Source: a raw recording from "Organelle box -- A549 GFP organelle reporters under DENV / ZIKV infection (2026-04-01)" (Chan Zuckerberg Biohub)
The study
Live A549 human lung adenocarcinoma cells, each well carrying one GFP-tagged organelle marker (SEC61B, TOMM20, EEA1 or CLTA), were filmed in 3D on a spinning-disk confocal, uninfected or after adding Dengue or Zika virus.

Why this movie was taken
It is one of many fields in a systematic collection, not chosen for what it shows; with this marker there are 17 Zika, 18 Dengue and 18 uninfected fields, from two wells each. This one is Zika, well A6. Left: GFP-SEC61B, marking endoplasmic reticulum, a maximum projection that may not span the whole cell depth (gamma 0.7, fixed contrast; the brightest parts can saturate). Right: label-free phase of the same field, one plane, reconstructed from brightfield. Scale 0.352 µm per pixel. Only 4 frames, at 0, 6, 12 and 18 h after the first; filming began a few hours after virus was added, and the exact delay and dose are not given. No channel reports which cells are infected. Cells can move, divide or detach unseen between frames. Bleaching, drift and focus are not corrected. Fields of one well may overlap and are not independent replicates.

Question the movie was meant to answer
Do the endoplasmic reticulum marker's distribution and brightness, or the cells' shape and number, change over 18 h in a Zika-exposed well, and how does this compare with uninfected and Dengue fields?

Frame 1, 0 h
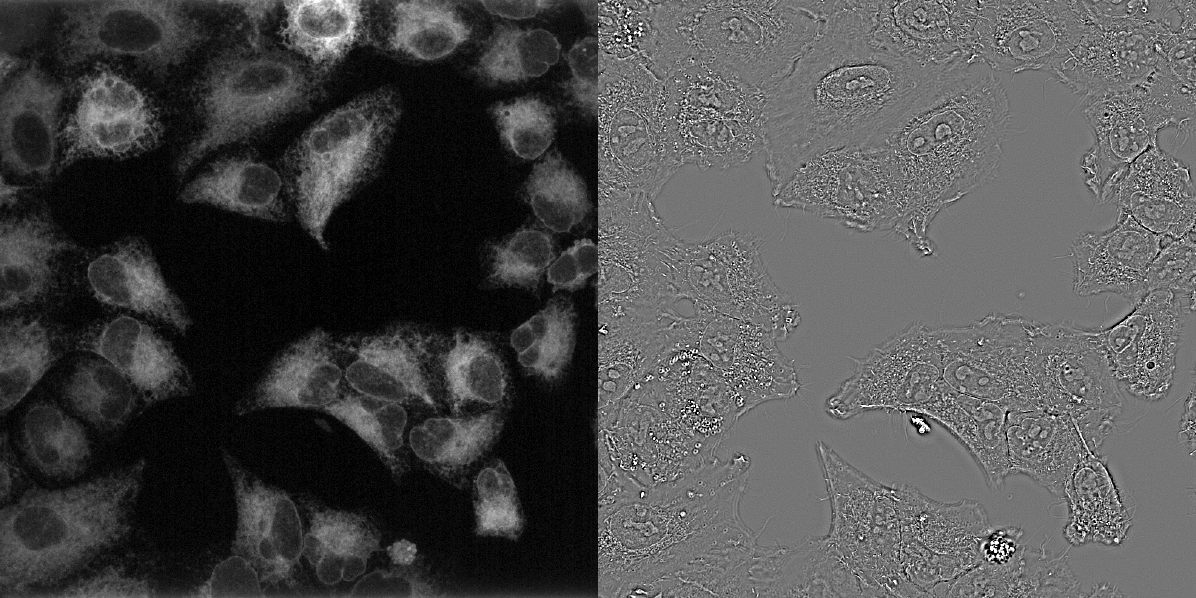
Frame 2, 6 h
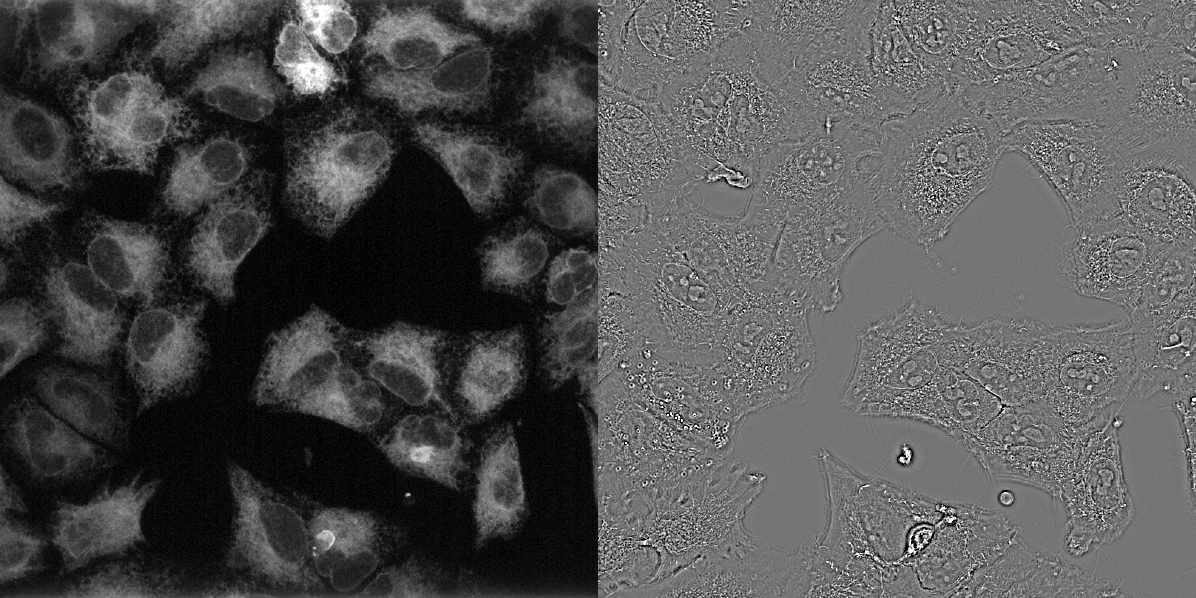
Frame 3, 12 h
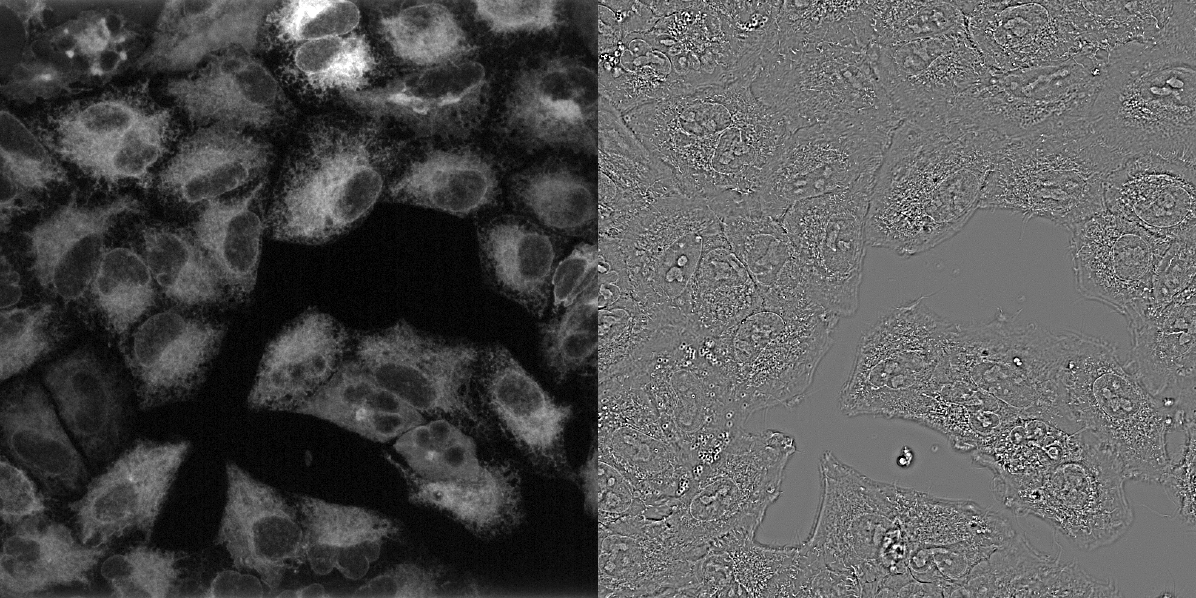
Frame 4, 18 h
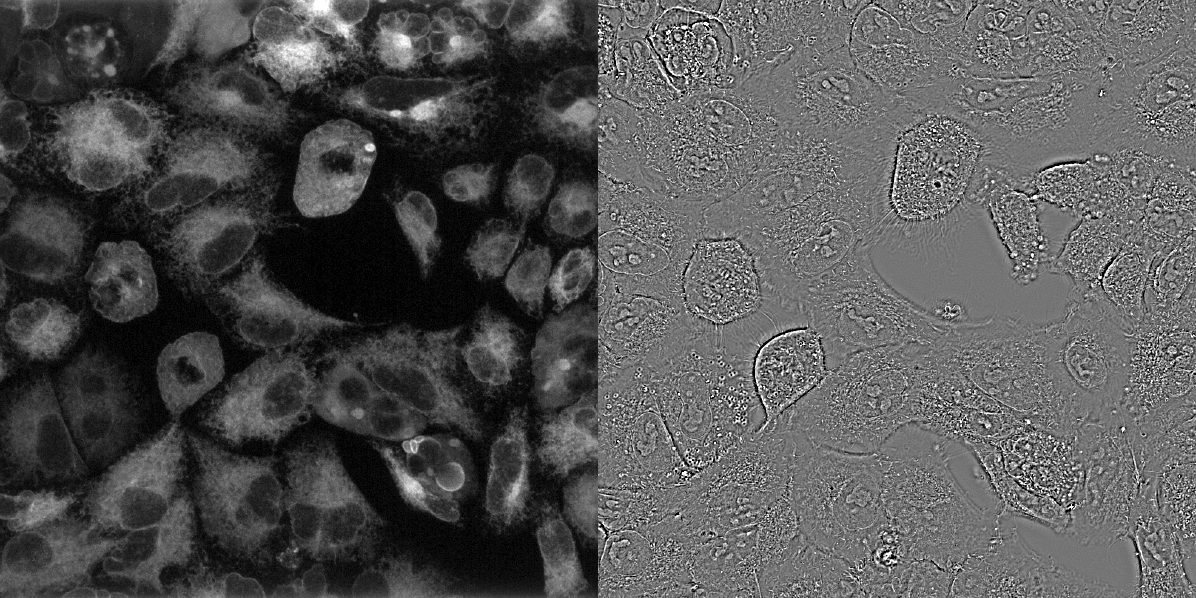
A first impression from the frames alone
Bright ER hub ringed by petal-like nuclear lobes in two adjacent cells. At 18 h each cell has a compact bright SEC61B mass in the middle of several marker-poor, rimmed nuclear lobes. The nucleus may be deformed around a growing membrane mass, possibly with cytoskeletal help. Flavivirus replication compartments at the ER are established in other work, but no viral label is present here. Lobed nuclei exist already at 0 h, so the ER could instead be filling a pre-existing nuclear hollow.

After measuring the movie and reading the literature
Flower-shaped nuclei ring a bright membrane hub
In all four virus-exposed fields examined, but neither of two uninfected ones, cells gathered their endoplasmic reticulum into bright lumps, and in a few of these cells the nucleus formed a ring of petals around the lump; in one of five sequences followed, both sister cells acquired petals after they had already divided.

The observation is real in both named cells at 18 h, and absent at 12 h. Each has a compact bright mass of ER marker among nuclear lobes; phase shows the same outlines, several with nucleolus-like bodies. The hubs reach 6.0 and 4.7 times the local median, against 2.3 for the brightest ER there at 12 h.

The cause is not settled. No channel shows virus, DNA or microtubules, frames are 6 h apart, and lobed nuclei were not counted blind.

The spot holds one cell with one smooth nucleus until 12 h. The pair are probably sisters born in the last interval, so a hollow present from the start is unlikely, but lobes made as the nuclei rebuilt after mitosis remain quite possible.

Five sequences were followed. In four, the second cell and the lobing appear in the same interval, so neither order is shown. In one, in another Zika well, two cells with ovoid nuclei and diffuse ER at 6 h, linked by a bridge-like phase feature, both carry flower nuclei and hubs at 12 h, with still two cells at 18 h. Identity rests on position and matching dim marker. Septa rise there, but over unequal arcs.

Hubs increase by 12-18 h in four of four virus-exposed fields (two Zika wells, one Dengue) and not in two uninfected ones. They are best read as the flavivirus replication compartment. PMC8699624 describes such a juxtanuclear, often toroidal body in Zika and Dengue infection, with a bean-shaped nucleus beside it; PMC10754076 shows its assembly live. What is left as new is the many-lobed ring, and its appearance after division in one sister pair.

Several results oppose a simple causal story. Many hub cells have bean-shaped or smooth nuclei. Uninfected2_8 has strongly lobed nuclei without a hub, one scoring 6 septa, and one near-miss with bright ER among lobes. A hub is thus neither necessary nor sufficient.

Could the processing create it? The maximum projection can stack lobes or ER from different depths into a ring, and ER lying over a nucleus could hide folds, including in the 6 h cells that look smooth. Single-plane phase argues against this for the main pair but is too unclear to settle it for the other. Gamma was undone before measuring, and saturation is slight. The movies are single fields chosen from a larger set, so frequencies are not estimated.

I judge this a more extreme case of a known effect. Imaging DNA, ER and tubulin in 3D every few minutes through division, in exposed and unexposed cells, then staining for virus, would decide.

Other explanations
1) Lobes arise at mitotic exit (incomplete joining of chromosome groups, micronuclei) and ER fills the hollow. For: in 4 of 5 sequences the extra cell and the lobes appear together; uninfected nuclei are often lobed; a DENV1_5 pair at 18 h is lobed without a compact hub. Against: 1 of 5, the ZIKV1_8 left pair, where both nuclei were ovoid after division. About 0.4 overall, 0.5 or more for the main pair.
2) Hollow present from 0 h. Against for the main pair: the 12 h nucleus has a smooth outline (0-1 septa). About 0.05.
3) Nuclear fragmentation in dying cells. For: rounded and blebbing cells are present late. Against: thin rims and surrounding ER network stay intact, and the ZIKV1_8 left pair last at least 6 h. About 0.1.
4) SEC61B overexpression aggregates. Against: the same marker gives few blobs in 2 of 2 uninfected fields. About 0.05 for the hubs.
5) Projection overlap of separate cells. Against: single-plane phase shows the main pair's lobes. About 0.03.

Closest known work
Nearest: PMC8699624 (opened by keyword). Zika and Dengue gather ER into a compact, often toroidal juxtanuclear viroplasm by 24 h, centrosome in its core, microtubules round it, and the nucleus 'typically distorted into a concave bean-like shape'. Same: hub, timing, core, nuclear distortion. Differs: SNB19 cells, one concavity; the passages read describe no petals and no sister cells, and say the few mitoses seen look normal. Left as new: the many-lobed ring and its appearance after division in one sister pair.
PMC10754076 (opened by keyword): live merging of ER clusters into a perinuclear replication compartment, independent of microtubules; no match for 'lobed', 'deform' or 'nuclear shape'.
PMC13517270 (opened by keyword): Zika NS3 alone builds a similar compartment; no nuclear lobing in the passages read.
PMC10766649 (opened by keyword): SUN2 links nucleus and cytoskeleton in flavivirus replication; no nuclear-shape match.
Abstracts only: PMC9640912, live ER reporter in Dengue; PMC5303270, Zika, extra centriolar foci and spindle mispositioning; PMC4350100, lobulation from microtubule detachment at telophase. The last two bear on rival 1.

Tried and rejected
Detector at ratios 1.6, 1.9 and 2.2: virus fields exceed uninfected at 12 and 18 h at all three, but at 2.2 the gap in the main movie is small (3 and 4 against 0-1), counts fall from 12 to 18 h in ZIKV2_3 and DENV1_5, and it missed the main movie's left hub, so it is an index only.
Septum count: uninfected2_8 (352,565) gives 6 with no hub, as many as the petal cells nearly; uninfected1_1 (218,240) gives 1. It therefore finds lobes but does not separate virus from control.
Pure relocation of marker: not supported, since marker in a fixed disk on the lower ZIKV1_8 cell goes 237, 373, 358 (6, 12, 18 h) and over fixed boxes on the main cell or pair 1428 to 1704 (12 to 18 h); neighbours and projection may contribute.
'Petals always form at mitotic exit': contradicted by 1 of 5 sequences. 'Petals always form in interphase': not shown by 4 of 5.
Not done: blind count of lobed nuclei per condition, 3D view, equal-arc septum comparison.

